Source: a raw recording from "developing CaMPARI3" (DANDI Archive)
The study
CaMPARI is a fluorescent calcium sensor that violet light converts permanently from green to red while calcium is high. It also dims reversibly on binding calcium, the opposite sign to GCaMP. The authors expressed CaMPARI1 and candidate variants in mice with viral vectors and compared them by two-photon imaging of visual cortex.

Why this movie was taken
It is one of many recordings in that comparison, here of the earlier sensor, CaMPARI1, delivered by local AAV injection (mouse C5, P60, sex unknown). Primary visual cortex, 110 µm deep by the recording's name; 950 nm excitation, 30 Hz. Left: fluorescence; active neurons should darken. Right: the same area, with the fall below each pixel's 85th percentile in this clip, in noise units, shown white. Each of 150 frames averages 6 raw frames (about 0.2 s apart, 0–29.8 s); central 320x492 px of the field, smoothed in space and time. The excerpt was placed to include the clearest local dip in the authors' traces, so it is not a random sample. Motion and bleaching are uncorrected; faint mottle is noise, and movement, bleaching, stray light or vessel shadows can also show. Scale is not recorded. The file does not say whether stimuli were shown; the metadata mention photoconversion, but no light timing is given.

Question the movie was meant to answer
Does CaMPARI1 fluorescence change over time in this field, and if so where, when, and is the change distinguishable from noise or movement?

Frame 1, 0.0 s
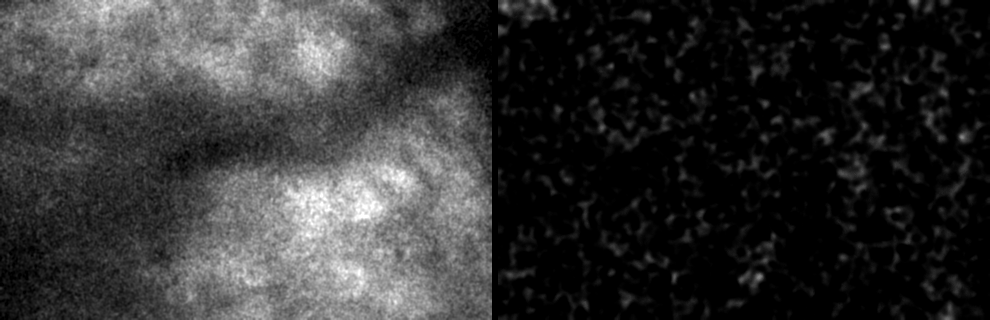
The tissue is superficial visual cortex, about 110 µm down, near where layer 1 usually gives way to layer 2/3 in mouse, so cell bodies would lie among dense dendrites and axons. Neurons carrying the AAV make CaMPARI1, and their resting fluorescence fills the bright, cloudy areas. Few somata have clear outlines, so neuropil and out-of-focus cells probably contribute much of the signal. The dark branching band between these areas is probably a blood vessel, or the shadow of one nearer the surface, since blood holds no sensor and absorbs light.

When a neuron fires, voltage-gated channels admit calcium, which binds the sensor's calmodulin; calmodulin then grips its partner peptide and the chromophore dims. Pumps and exchangers clear the calcium and brightness returns, typically over a second or more. A real response should therefore be a cell-sized or neuropil patch that darkens together and then recovers, whereas movement should shift edges across the field.

At this moment no neuron stands out as active. The drop map holds only faint, scattered mottle, and the small ring in the close-up is no stronger than its surroundings, so it is probably chance noise. This looks like a quiet baseline, although weak or sparse firing could go undetected.

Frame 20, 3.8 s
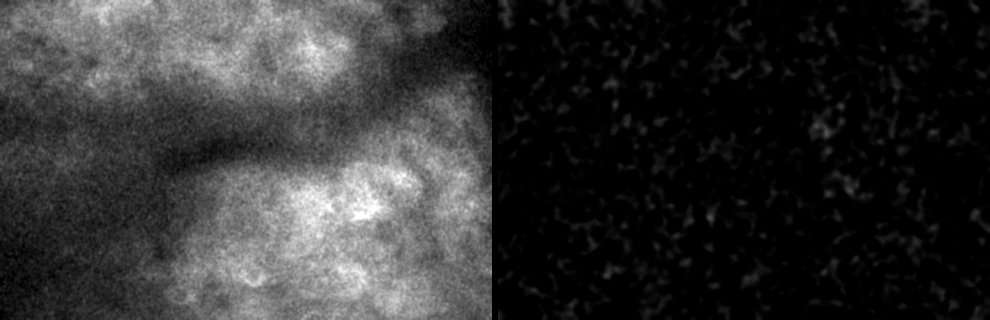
The cortex stays at its quiet baseline: no neuron or patch of neuropil shows a clear dimming and recovery that would report a calcium rise. The faint mottle in the drop map thins until about 2.6 s and then returns slightly, because the whole field brightens by about 2% and then loses most of that again. A change shared by labelled tissue and vessel does not report firing by particular cells.

One small spot inside the dim vessel band is the exception. It is a faintly brighter structure above the band's darkest core, perhaps a labelled process or an out-of-focus cell. It stands out at 0.6 s and again at 3.2–3.8 s, but underneath it darkens gradually, by about 8% in total, with a partial rebound near 2.4 s. A slide over some three seconds is slow for the onset of a spike-driven calcium rise; a drift in focus or a change in vessel diameter could produce it, so I would not call it a neuronal response.

Fine structure is clearer than at the start, including a bright arc beside dark round areas in the lower tissue. These may be cell bodies: neuronal CaMPARI constructs commonly carry a nuclear export signal, so nuclei should look dark. The gain probably reflects less noise or a slight focus shift, not calcium.

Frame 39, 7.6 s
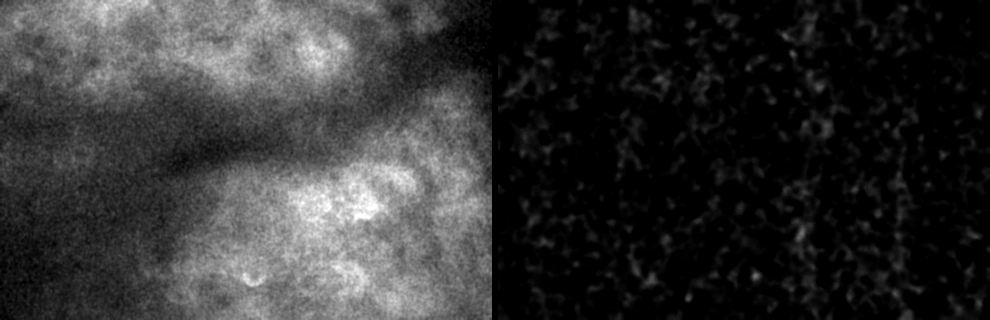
The one candidate for local activity is the small spot inside the vessel band. It stays dim in place through about 6.0 s while the surrounding mottle almost vanishes, then returns by 6.6 s to roughly the brightness it had at the start. About three seconds near its lowest level followed by a quick partial recovery could be a calcium rise in a small cell body or process, with CaMPARI1 brightening again as calcium is cleared. The slide into that low was slow, however, and the structure is weakly labelled and surrounded by vessel, where a change in vessel diameter, blood flow or focus could also lower the signal, so its origin stays open.

The mottle vanishes around 5.6 s because the whole field is then at its brightest. From about 6 s labelled tissue and vessel dim together, by 4–5% at 7.2 s, and faint dimming returns everywhere. Calcium entry into labelled neurons should spare the sensor-free vessel, so a general brightness change explains this better. The lower arc and its bright neighbours also sharpen by 7.6 s, which favours a slight focus shift as well. No clearly outlined neuron responds.

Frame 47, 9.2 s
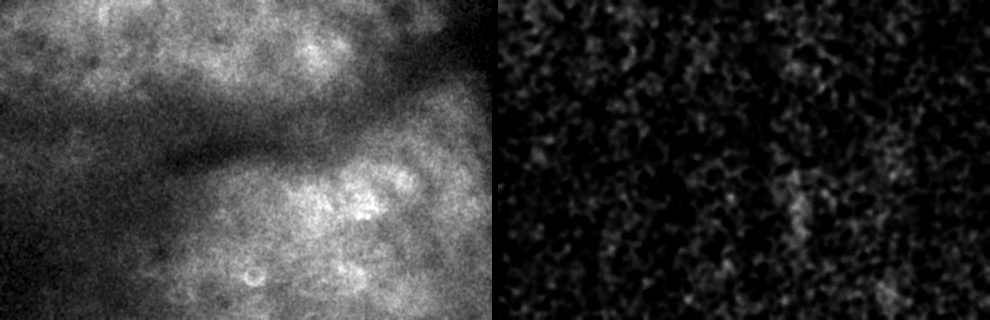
Between 8.6 and 9.0 s the imaged plane probably shifts slightly within the cortex, while the whole field loses brightness; neither change reports firing. The small arc in the lower tissue closes into a ring around a dark centre. Calcium would change the sensor's brightness, but it should not complete a cell's outline, so a slightly different optical slice is probably coming into view. The tissue also moves sideways by about 2% of that cell's width over the same moment. The ring fits a cell body with cytoplasmic CaMPARI1 around a sensor-poor nucleus, which supports the earlier reading.

From about 8.4 s labelled tissue and vessel dim together, by roughly 3% at 9.2 s, so faint dimming rises across the whole map. It is strongest in an elongated strip beside the brightest cell cluster. The strip could look like a dendrite there, but the same straight strip also crosses the vessel and the tissue beyond it, and a parallel one lies beside it. A dendrite or active neuropil would follow labelled tissue and spare blood, so the strips are probably an effect of scanning or stray light that shows best where fluorescence is brightest.

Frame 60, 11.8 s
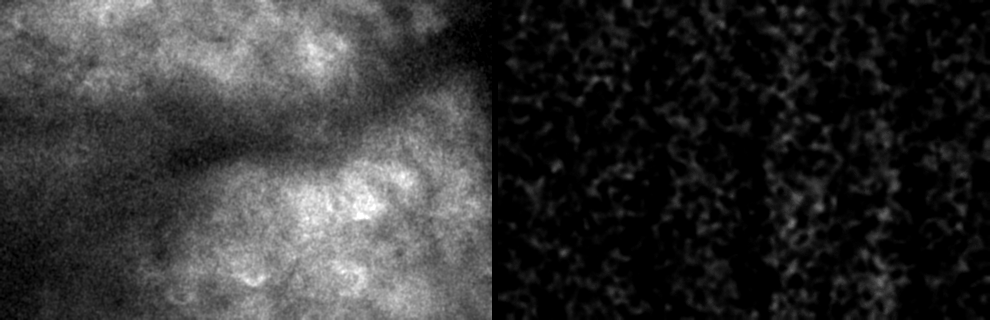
The imaged plane of cortex probably drifts back toward its earlier position, and no labelled neuron shows a convincing calcium response. The cell body's ring of cytoplasmic CaMPARI1 holds through 9.6 s, begins to open around 10.0 s, and is an arc again by 11.0–11.8 s. Dimming across the field deepens until about 10.0 s, when tissue and vessel alike are about 4% below their level at 8 s, and only about half of that is regained by 11.2–11.8 s. The outline therefore returns while brightness is still low, which suggests two separate causes: a slight tissue or focus shift for the outline, and a general change in illumination or light collection for the brightness.

The strip beside the brightest cell cluster no longer looks like a dendrite. It is one of several straight, parallel bands that run through tissue on both sides of the vessel and across the vessel itself, and they all drift slowly and steadily in the same direction. Neuropil activity should follow labelled tissue and spare blood, so an instrumental pattern is much likelier. The bands alter brightness by only about 2–3%, but a weak calcium signal could be hidden beneath them, or mimicked where one crosses bright tissue.

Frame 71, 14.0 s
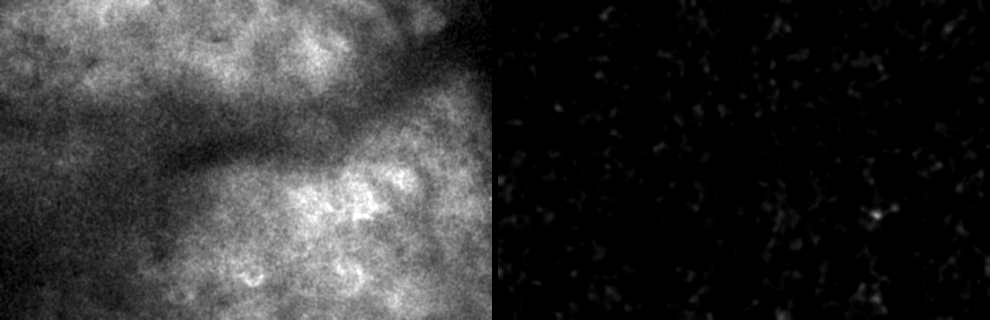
A small structure at the lower edge of the brightest cell cluster dims locally, giving the best candidate so far for a calcium rise outside the vessel band. Its signal falls by about 10% between 12.6 and 13.8 s and stays low at 14.0 s, with a weaker neighbour beside it. The rest of the map clears because the whole field is brightening, so this spot is darkening against the trend. It is about half as wide as the ringed cell body, so calcium entering a dendrite or part of a soma could explain it, with CaMPARI1 dimming as it binds.

Movement is an equally serious explanation. The whole field shifts by about half a pixel between 12.8 and 13.6 s, just as the spot appears, and the spot borders very bright tissue where even a small shift darkens one side of an edge. The lower cell's arc also curls back toward a ring near 13.2 s, which suggests that depth changed as well. One of the drifting bands lies over the site too, though it removes only about 2%. Recovery in place while the field holds still would support a calcium response.

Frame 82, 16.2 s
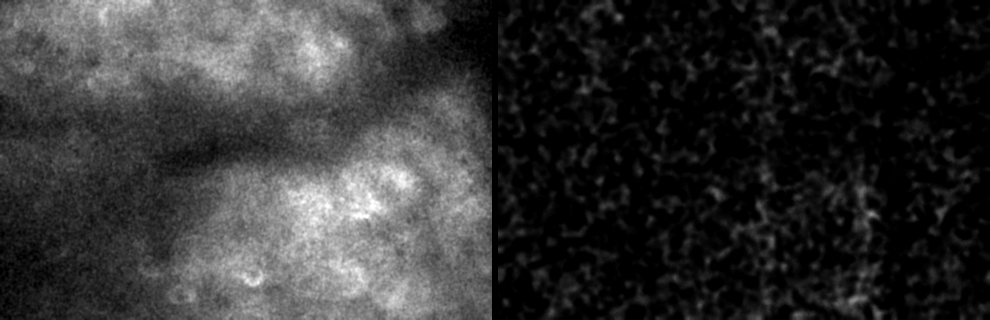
The small structure at the lower edge of the brightest cell cluster recovers partly, but later than the drop map suggests. The spot seems to fade from 14.0 to 14.8 s because the whole field brightens, peaking near 14.4 s. Against the rest of the tissue the structure is still about 9% dim at 15.0 s and regains roughly half of that by 15.6 s. About two seconds of dimming would suit calcium being cleared from a dendrite or part of a soma. However, the field's displacement, which appeared with the spot, also relaxes over this period, so movement remains as likely.

From 15.2 s dimming spreads through labelled tissue and vessel alike as the field loses about 4% of its brightness, and by 16.2 s the same site is dim again within one of the straight drifting bands. The dimming looks strongest in the labelled tissue below the vessel, so a broad neuropil calcium rise could contribute, but brighter tissue also shows a general brightness loss more readily. A second small ring, probably another cell body with a sensor-poor nucleus, becomes clearer beside the lower arc by 16.2 s, suggesting another slight focus shift. No outlined neuron dims as a unit.

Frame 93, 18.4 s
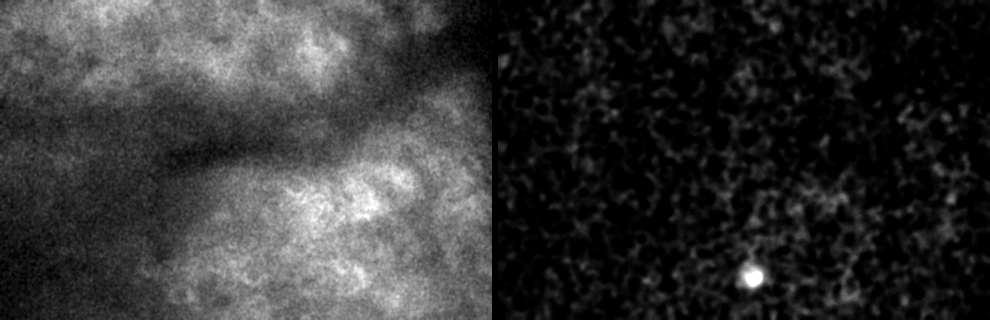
The neuron outlined by the lower arc probably fires a burst, giving the first convincing calcium response. Its cytoplasmic CaMPARI1 is still bright at 17.2 s, starts to fade by 17.6 s, and by 18.4 s has lost about 20% of its brightness, so the arc has almost merged into the neuropil. The drop is compact, soma-sized and about twice as deep as the deepest dip at other places in the labelled tissue, as expected if calcium entering during spikes binds the sensor throughout the cell body. A short extension at 17.8–18.0 s could be the base of a dendrite, though it is no stronger than local noise. The dark centre dims by about 15% as well, probably because cytoplasm above and below the nucleus contributes light there.

The field holds still to within a small fraction of a pixel while the neuron dims, and earlier shifts reshaped this cell without dimming it so strongly. A local change of depth remains possible, so recovery of the same arc would be the key test. One of the drifting bands crosses the neuron at this time, but it removes only about 3% and cannot account for the drop. Weak diffuse dimming around the brightest cluster comes with a loss of about 2% across the whole field, so it is probably a general brightness change.

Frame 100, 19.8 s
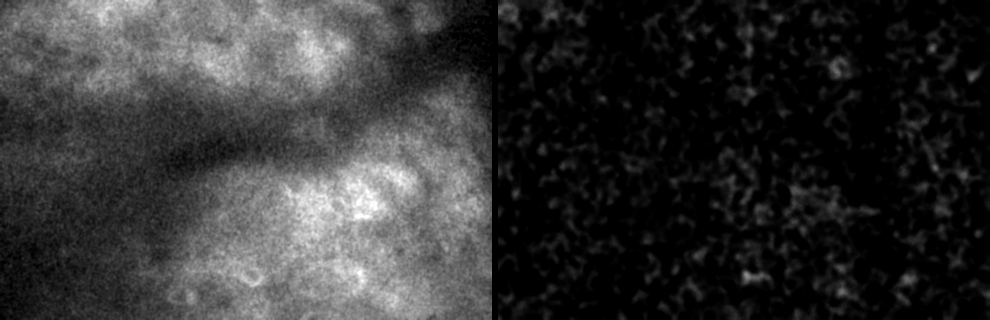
The neuron outlined by the arc begins to recover in place, meeting the test set in the last note and strengthening the case for a calcium response. Its dimming is near its deepest through 18.8 s, then eases; by 19.6–19.8 s about half of the lost brightness is back and the arc of cytoplasmic CaMPARI1 is visible again around the same dark centre. Spiking probably slowed or stopped near 18.8 s; pumps and exchangers would then clear calcium, letting it leave the sensor's calmodulin so that the chromophore brightens.

The fall took a little under a second, and the return is slower: at 19.8 s the arc is still about 9% below its earlier level. That asymmetry suits calcium entry followed by clearance, and CaMPARI1 is known for slow calcium unbinding [PMC6202339], though smoothing blurs the timing. The sustained low suits a burst better than a single spike, but spikes were not recorded. The neighbouring small ringed cell stays visible without comparable dimming, and the field does not move, so a shift confined to one cell is now less likely. Weak dimming around the brightest cluster fades as the field brightens, so it probably reports no calcium.

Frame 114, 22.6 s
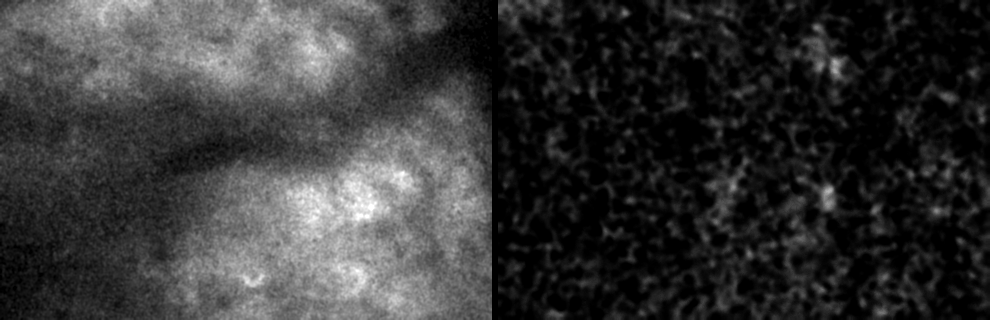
The arc neuron finishes recovering, more slowly than the fading spot suggests. Its arc is still about 7% below its earlier brightness at 20.4–20.8 s and reaches that level only near 22.4 s, some 3.5 s after the deepest point. Calcium clearance together with slow unbinding from CaMPARI1 would give such a tail, although a small focus change could contribute to the last few percent. No second burst is evident.

A narrower structure inside the brightest cluster, in the darker gap between two bright lobes, becomes the next candidate. Its dimming gathers from diffuse mottle by 20.8 s and holds as a small two-part spot through 21.6 s, while the rest of the field is nearly quiet. Calcium in a dendrite or part of a soma could cause it. However, it has no cell outline, and one of the drifting bands is crossing the gap just then. What remains beyond the band is no deeper than the fluctuations at many quiet places.

Its strengthening by 22.6 s is less informative, because the whole field, vessel included, loses about 3–4% of its brightness from 21.6 s, and a second spot grows beside bright tissue across the vessel. The small ringed cell fades and the arc opens, so a focus shift is probably contributing.

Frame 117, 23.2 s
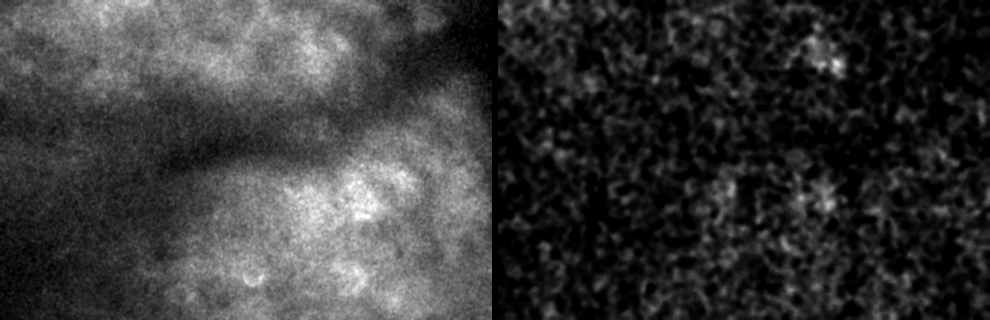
A patch of bright tissue across the vessel becomes the strongest candidate for a calcium rise since the arc neuron's burst, but it is only marginally above noise. Its dimming grows from 22.6 s and holds as a two-part patch at 23.0–23.2 s. The whole field, vessel included, has lost about 4% by now, and the patch has lost a further 4–5% of its own. Calcium entering neuropil, or an out-of-focus soma and its dendrites, could dim CaMPARI1 across an area like this, but the patch has no cell outline and has yet to recover, and local dips nearly as deep turn up by chance elsewhere in the labelled tissue. The field moves little while it forms, so sideways movement is a weak explanation; a change in depth is not excluded.

The structure between the two cluster lobes becomes less convincing as a single dendrite or soma: its compact spot weakens and breaks up by 23.2 s while a neighbouring spot strengthens. Smaller dim patches appear elsewhere in the labelled tissue, as expected when the general brightness loss is added to noise.

The arc neuron keeps its bright cytoplasm, with no sign of a second burst. Recovery of the patch across the vessel while the field stays dim would favour calcium.

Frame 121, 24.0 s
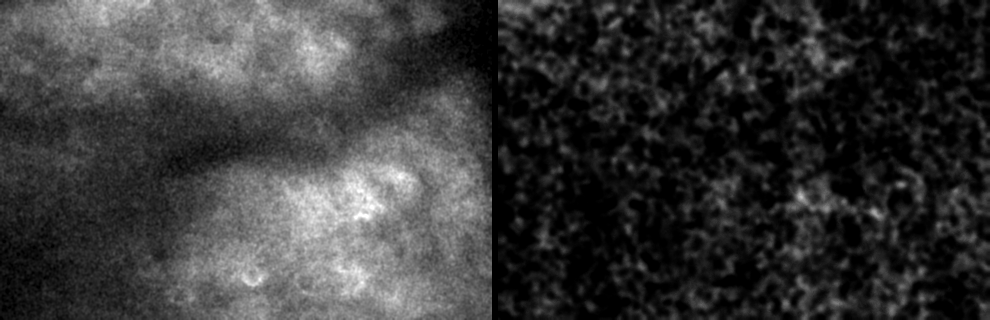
The patch across the vessel recovers locally: its dimming weakens from 23.4 s and is little more than scattered mottle by 24.0 s, although the field as a whole stays about 3–4% below its level before 22 s. A general brightness change therefore cannot account for the recovery, and a rise and fall of about a second suits calcium entering and then being cleared from neuropil or an out-of-focus cell. The event is only about 4–5% deep, however, close to the largest chance fluctuations elsewhere, and has no cell outline, so it remains a possible response, far weaker than the arc neuron's.

In the brightest cluster, dimming regroups along the edges of the lobes. By 23.8–24.0 s a faint ring of dimming borders the outer lobe, while that lobe sharpens into a hooked outline. Calcium in a soma should dim its bright cytoplasm, as it did in the arc neuron; dimming around the outside of a bright structure fits a small movement or focus shift better. The arc neuron supports this: its outline begins to close toward a ring by 24.0 s while its cytoplasm stays bright, so it shows no second burst.

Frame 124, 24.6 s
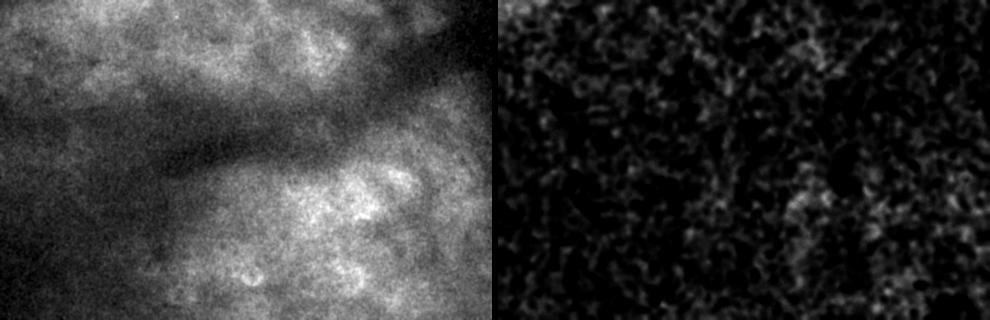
The outer lobe of the brightest cluster gives no sign of a calcium response: the ring of dimming around it breaks up by 24.2 s while the lobe stays bright. A border that fades this fast, without the labelled interior darkening, still fits a small movement or focus shift better than spiking.

Dimming persists on the cluster's inner flank, where one spot stays in place and by 24.4–24.6 s spreads into two patches, with a faint trail below. Mottle thins over the vessel and much of the field, so this is probably more than noise. Calcium lingering in a dendrite or nearby neuropil could hold CaMPARI1 dim here, but no soma darkens as a unit. The trail also resembles the earlier strips, and tissue toward the field's edge stays dim too, so an optical cause remains likely.

The arc neuron's outline softens slightly by 24.6 s without a matching local drop, which suggests a focus change, not a second burst.

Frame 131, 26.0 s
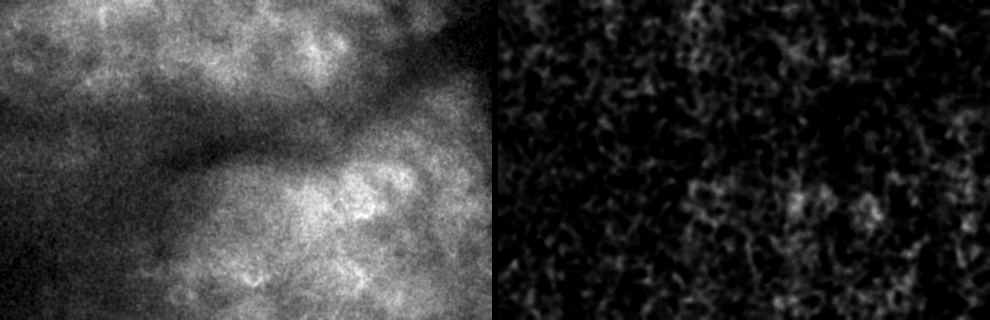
A soma-sized patch at the lower edge of the brightest cluster becomes a new candidate for a calcium rise. Its dimming gathers from scattered mottle by 25.2 s, strengthens by 25.6 s and holds in place to 26.0 s, when it looks roughly like a ring. Calcium binding CaMPARI1 in the cytoplasm around a sensor-poor nucleus could produce that shape, but the patch is far weaker than the arc neuron's response and matches no clear cell outline.

A slight focus shift is a strong alternative. The small ringed cell beside the arc neuron reappears, the arc itself flattens into a shallow V, and the cluster's lobes take on sharper, looped outlines. Because the patch borders these lobes, their reshaping could darken it without any spiking.

On the inner flank, dimming persists while the trail below it fragments, so calcium and movement remain unresolved there. The arc neuron's remaining bright cytoplasm gives no sign of a second burst. Recovery of the new patch while the lobes keep their shape would favour calcium.

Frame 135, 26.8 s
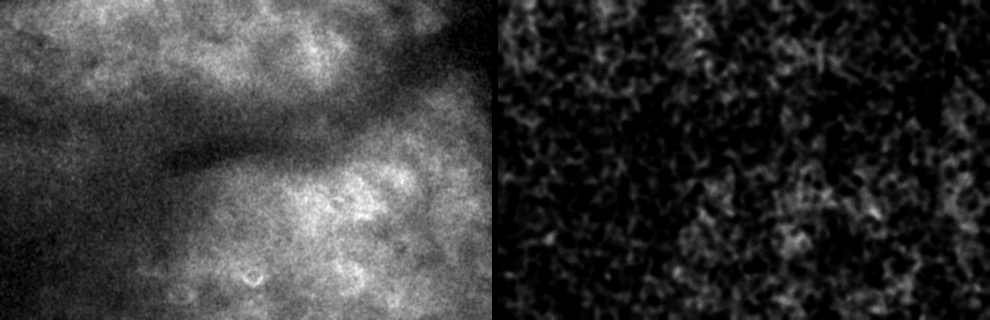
The imaged plane of cortex probably shifts again, so the patch at the lower edge of the brightest cluster does not pass the test set in the last note. Its dimming shrinks from 26.2 s to a small bright-edge remnant by 26.8 s, but the cluster's lobes lose their looped outlines at the same time, and a tiny ring with a dark centre appears among them. Calcium clearance and a changed optical slice therefore cannot be separated.

The compact dimming on the inner flank also breaks up and spreads, while a roughly soma-sized patch gathers just below it from 26.4 s and is strongest by 26.6–26.8 s. Calcium entering an out-of-focus soma or local neuropil could dim CaMPARI1 there, but the patch matches no clear cell outline and is weaker than the arc neuron's burst. Dimming also rises in other labelled tissue, including across the vessel.

The arc neuron closes from a V into a bright ring, which supports a focus shift and shows no second burst.

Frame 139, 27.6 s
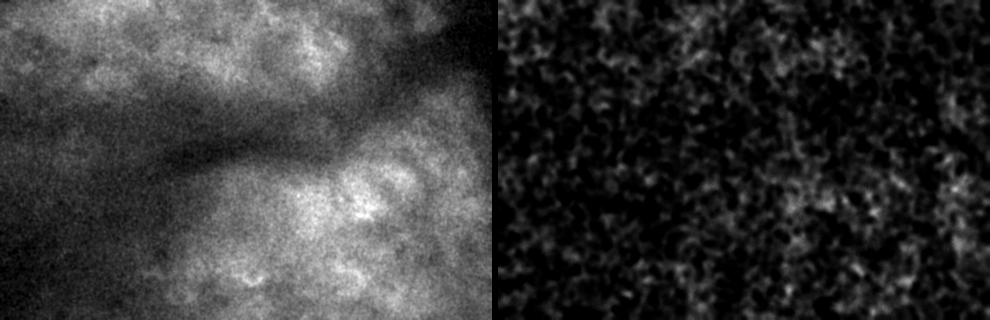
The soma-sized patch below the inner flank recovers in place, but this is still not clear evidence that a neuron fired. Its dimming holds to 27.0 s, shrinks to a compact core by 27.2-27.4 s and is only a faint smudge by 27.6 s. A rise and fall of a little over a second would suit calcium entering neuropil or an out-of-focus soma, then being pumped out so that CaMPARI1 brightens. However, the arc neuron's ring flattens and softens over the same interval, and the tiny ring among the cluster's lobes disappears, so the imaged plane is probably shifting again.

Just above, dimming along the inner flank gathers into a band by 27.4 s and splits into two patches by 27.6 s, with no cell outline. A faint streak also appears over the vessel, where sensor-free blood cannot report calcium, so an optical cause is likely for at least part of this pattern. The arc neuron shows no matching local drop, so its softer outline is not a second burst.

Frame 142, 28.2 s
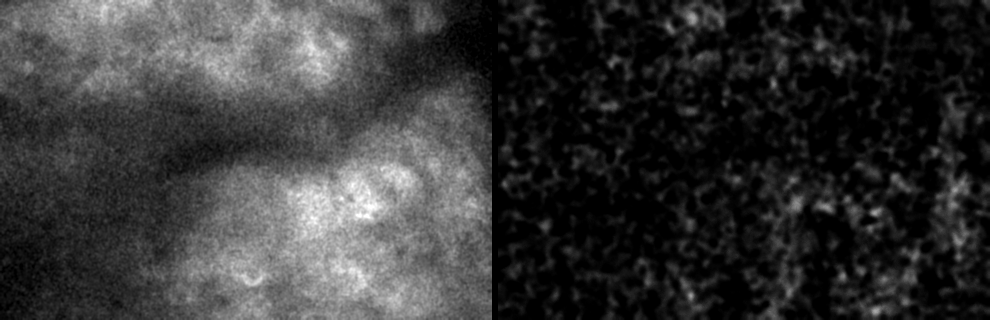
No labelled neuron shows a new calcium response. The two patches on the inner flank of the brightest cluster hold their places through 28.2 s and stand out more only because the mottle around them, vessel included, thins. A drop that stays this steady, without a cell outline or recovery, could be calcium lingering in neuropil, but a lasting small offset of tissue or focus, with a drifting band laid over part of the flank, explains it at least as well. The smudge below the flank fades into its surroundings.

A thin trail emerges from the inner patch by 28.0 s and runs to the field's edge. A dendrite lying in the plane could look like this, yet it follows no visible labelled process, tissue across the vessel is dim along the same line, and it runs parallel to the strip near the field's side. Both lines belong to the set of straight bands that has been drifting slowly through the field, so the trail is very probably instrumental and carries no calcium signal. The streak over the vessel is nearly gone by 28.0 s.

The arc neuron's cytoplasm stays bright as its arc curls slightly, so it has not fired a second detectable burst.

